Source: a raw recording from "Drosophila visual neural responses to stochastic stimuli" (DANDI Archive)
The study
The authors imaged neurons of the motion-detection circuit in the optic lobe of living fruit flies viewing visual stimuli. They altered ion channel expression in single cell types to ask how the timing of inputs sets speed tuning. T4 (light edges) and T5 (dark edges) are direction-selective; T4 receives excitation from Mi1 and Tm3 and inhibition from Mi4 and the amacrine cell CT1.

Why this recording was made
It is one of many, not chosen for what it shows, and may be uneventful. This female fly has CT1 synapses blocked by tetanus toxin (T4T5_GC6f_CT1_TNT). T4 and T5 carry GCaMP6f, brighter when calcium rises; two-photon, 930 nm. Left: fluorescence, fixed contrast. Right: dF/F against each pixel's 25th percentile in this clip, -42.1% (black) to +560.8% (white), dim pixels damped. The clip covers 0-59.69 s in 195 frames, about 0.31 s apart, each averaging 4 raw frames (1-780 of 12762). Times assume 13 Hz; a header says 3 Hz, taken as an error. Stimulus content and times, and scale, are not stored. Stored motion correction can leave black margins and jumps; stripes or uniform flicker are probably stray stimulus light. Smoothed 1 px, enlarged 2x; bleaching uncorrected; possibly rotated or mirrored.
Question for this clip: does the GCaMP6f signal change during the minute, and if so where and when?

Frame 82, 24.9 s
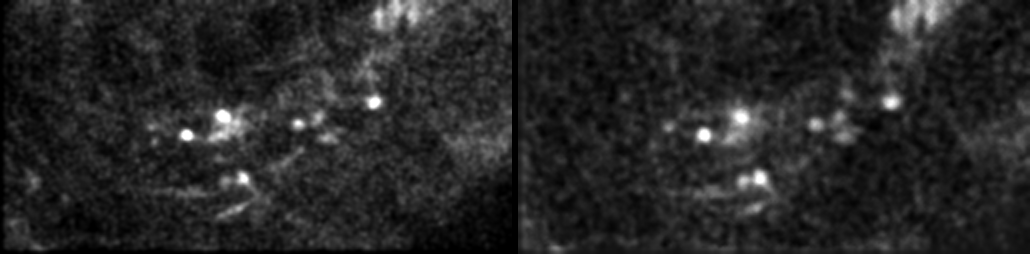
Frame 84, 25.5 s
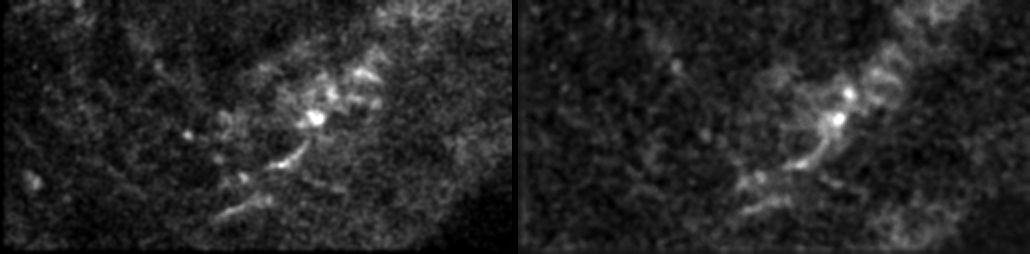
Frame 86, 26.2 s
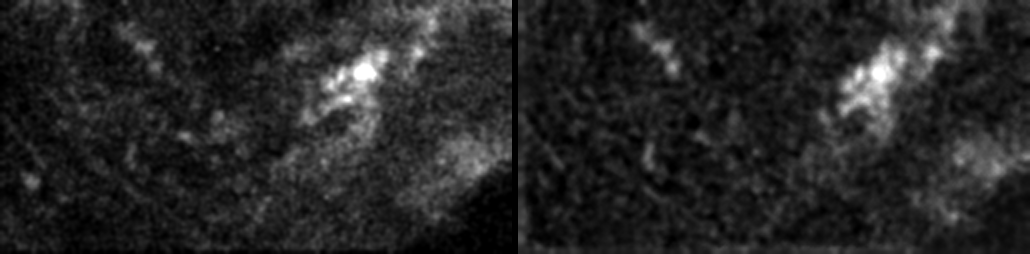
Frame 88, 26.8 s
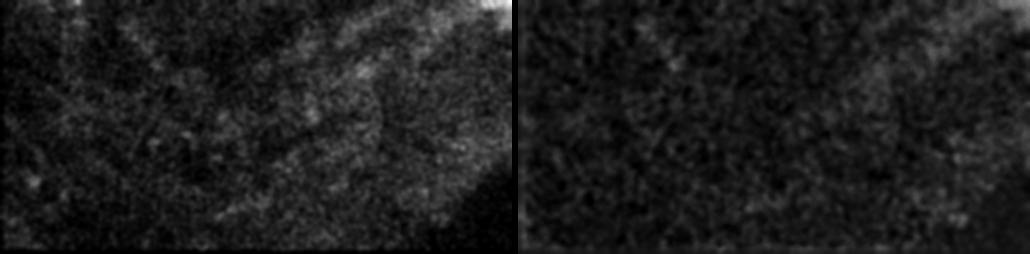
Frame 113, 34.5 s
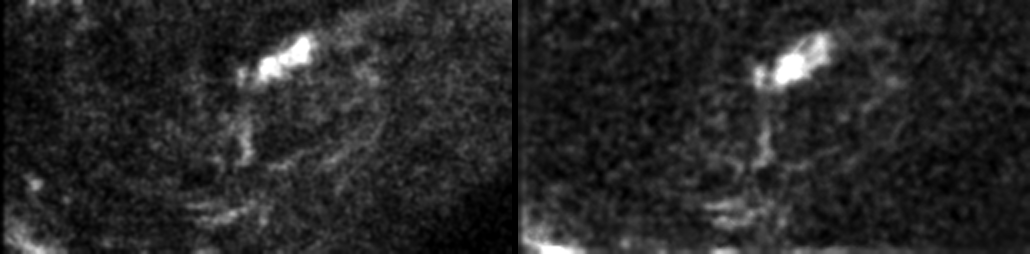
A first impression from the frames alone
Border strip responds in both travel directions, but only in bouts 2 and 4: a candidate single-polarity dendritic layer. Frames: this strip is clearly active in the second bout (faint at the field's side edge from about 22.2 s, lower along the border at 25.5 s, back toward the side edge at 26.2 s). It is active again in the fourth (broad patch at 46.5 s, weaker trace farther down the border at 47.4 s). It stays nearly silent in the first bout and has no comparable patch in the third. Its peak seems to travel one way along the border in bout 2 and the other way in bout 4, like the main waves. Unlike the main strips, the same tissue serves both directions. Its signal is also diffuse and fine-grained, without large puncta. Known: T4 dendrites (medulla) and T5 dendrites (lobula) each serve one contrast polarity and intermingle all four direction subtypes, whereas lobula plate layers separate direction and mix polarity. Inference: the strip may be the dendritic layer of one pathway, beside lobula plate layers. If bouts 2 and 4 are dark edges, T5 dendrites fit.

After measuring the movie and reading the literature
Border strip probably answers only to dark edges
In one fly a strip of optic-lobe tissue lit up in the two of four stimulus bouts during which stray display light dimmed, in both sweep directions, and not in the two during which it brightened, which suggests (but does not prove) that it holds the input branches of the dark-edge motion cells (T5).

The strip beside the unlabelled corner is active in 2 of 4 bouts. It rises by 1.28 and 1.96 dF/F in bouts 2 and 4 and by 0.28 and 0.21 in bouts 1 and 3, within the quiet maximum of 0.33. The main layers answer in the bouts where it is silent. Travel along the border is clear in bout 4; in bout 2 the low end leads but the side edge was already raised, so the reversal is only partly shown.

What the fly saw is not stored. The unlabelled corner nevertheless records stray display light, which rises across bout 1, falls across bout 2, rises across bout 3 and falls through and after bout 4, with similar steps in dark and bright tissue. I infer light, dark, light and dark edges. The strip peaks after 86% of the dimming in bout 2 and 18% in bout 4, about what opposite sweeps across one place would give. Against this, at the bout 4 peak the light has scarcely begun to fall.

On this reading the strip follows polarity (index -0.64) more than direction (0.19), whereas two main layers follow direction; a third main region is itself light-leaning. Pixels active only in bouts 2 and 4 form one border patch (351 of 480), larger than any light-only patch at two of three thresholds but not at the strictest.

T5 dendrites in lobula layer 1 fit best: fibres lie between the main layers and the strip, and unlabelled tissue beyond it, as the chiasm anatomy predicts. The anatomical identity and the cause are untested; they need a stain, a T5-only line and the stimulus log.

It repeats weakly. One of five other movies, also CT1-blocked, has a large dark-bout patch; four do not, including the CT1-blocked fly with the most similar geometry. Fields of view differ.

Could processing have made it? Averaging four raw frames blurs timing to 0.31 s and limits the direction claim. The single optical plane cannot show depth. The excerpt is 780 of 12762 raw frames, so two sweeps of each kind could mislead. dF/F against the 25th percentile inflates dim tissue, but would do so in all four bouts. Motion correction is too small to explain it.

OFF responses of T5 cells, and of their lobula dendrites, are published. Only their persistence under CT1 block might be new, and one clip cannot establish that. The source paper could not be opened.

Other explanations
T4 dendrites (ON): needs the light sign or edge order to be misread; about 8%. Seen for: bout 4 peak precedes most of the dimming. 
Lobula plate layer or T5-dominated terminals: about 10%; would have to ignore both light sweeps while neighbours answer; no stain excludes it. 
T5 axons or cell-body fibres: about 7%; diffuse texture in bout 4 speaks against. 
Chance or adaptation with two sweeps of each kind: about 5%; untested. 
Sweeps 1 and 3 missed this place: unlikely, the right main layer answered all four bouts (1.69, 1.68, 0.96, 0.77). 
Shift, bleaching or light leak: excluded as sole cause by shift simulation, return to baseline and uniform additive light.

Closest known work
Nearest, PMC8371135 (opened): GCaMP6f in T5 dendrites in the lobula with OFF receptive fields. Same: OFF responses at that site. Differs: T5-only labelling, bars, CT1 intact. 
PMC7069908 (opened): T4 answers ON edges, T5 OFF edges. 
PMC5582866 (opened): T5 dendrites in the innermost lobula layer, T4 dendrites in the proximal medulla. 
PMC6797552 (opened): chiasm anatomy, T5 in Lo1, CT1 in M10 and Lo1. 
PMC13211874 (opened): moving ON and OFF edges used to identify T4/T5 terminals. 
PMC5047565 (opened): lobula plate terminals, gratings. 
Left as new: only the CT1-blocked condition, untested here.

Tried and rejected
Shift artefact (under 5%); light leak as the signal; loss of focus in bouts 1 and 3. All six bout pairings were run as a check on pattern-picking: 1-2 and 3-4 give large direction patches, 2-4 the border patch, 1-4 almost nothing, but the 2-4 advantage over 1-3 fails at threshold 0.5. other3 rejected as a repeat. other6's strip rejected as a clean ON counterpart because it also responds in bout 2.

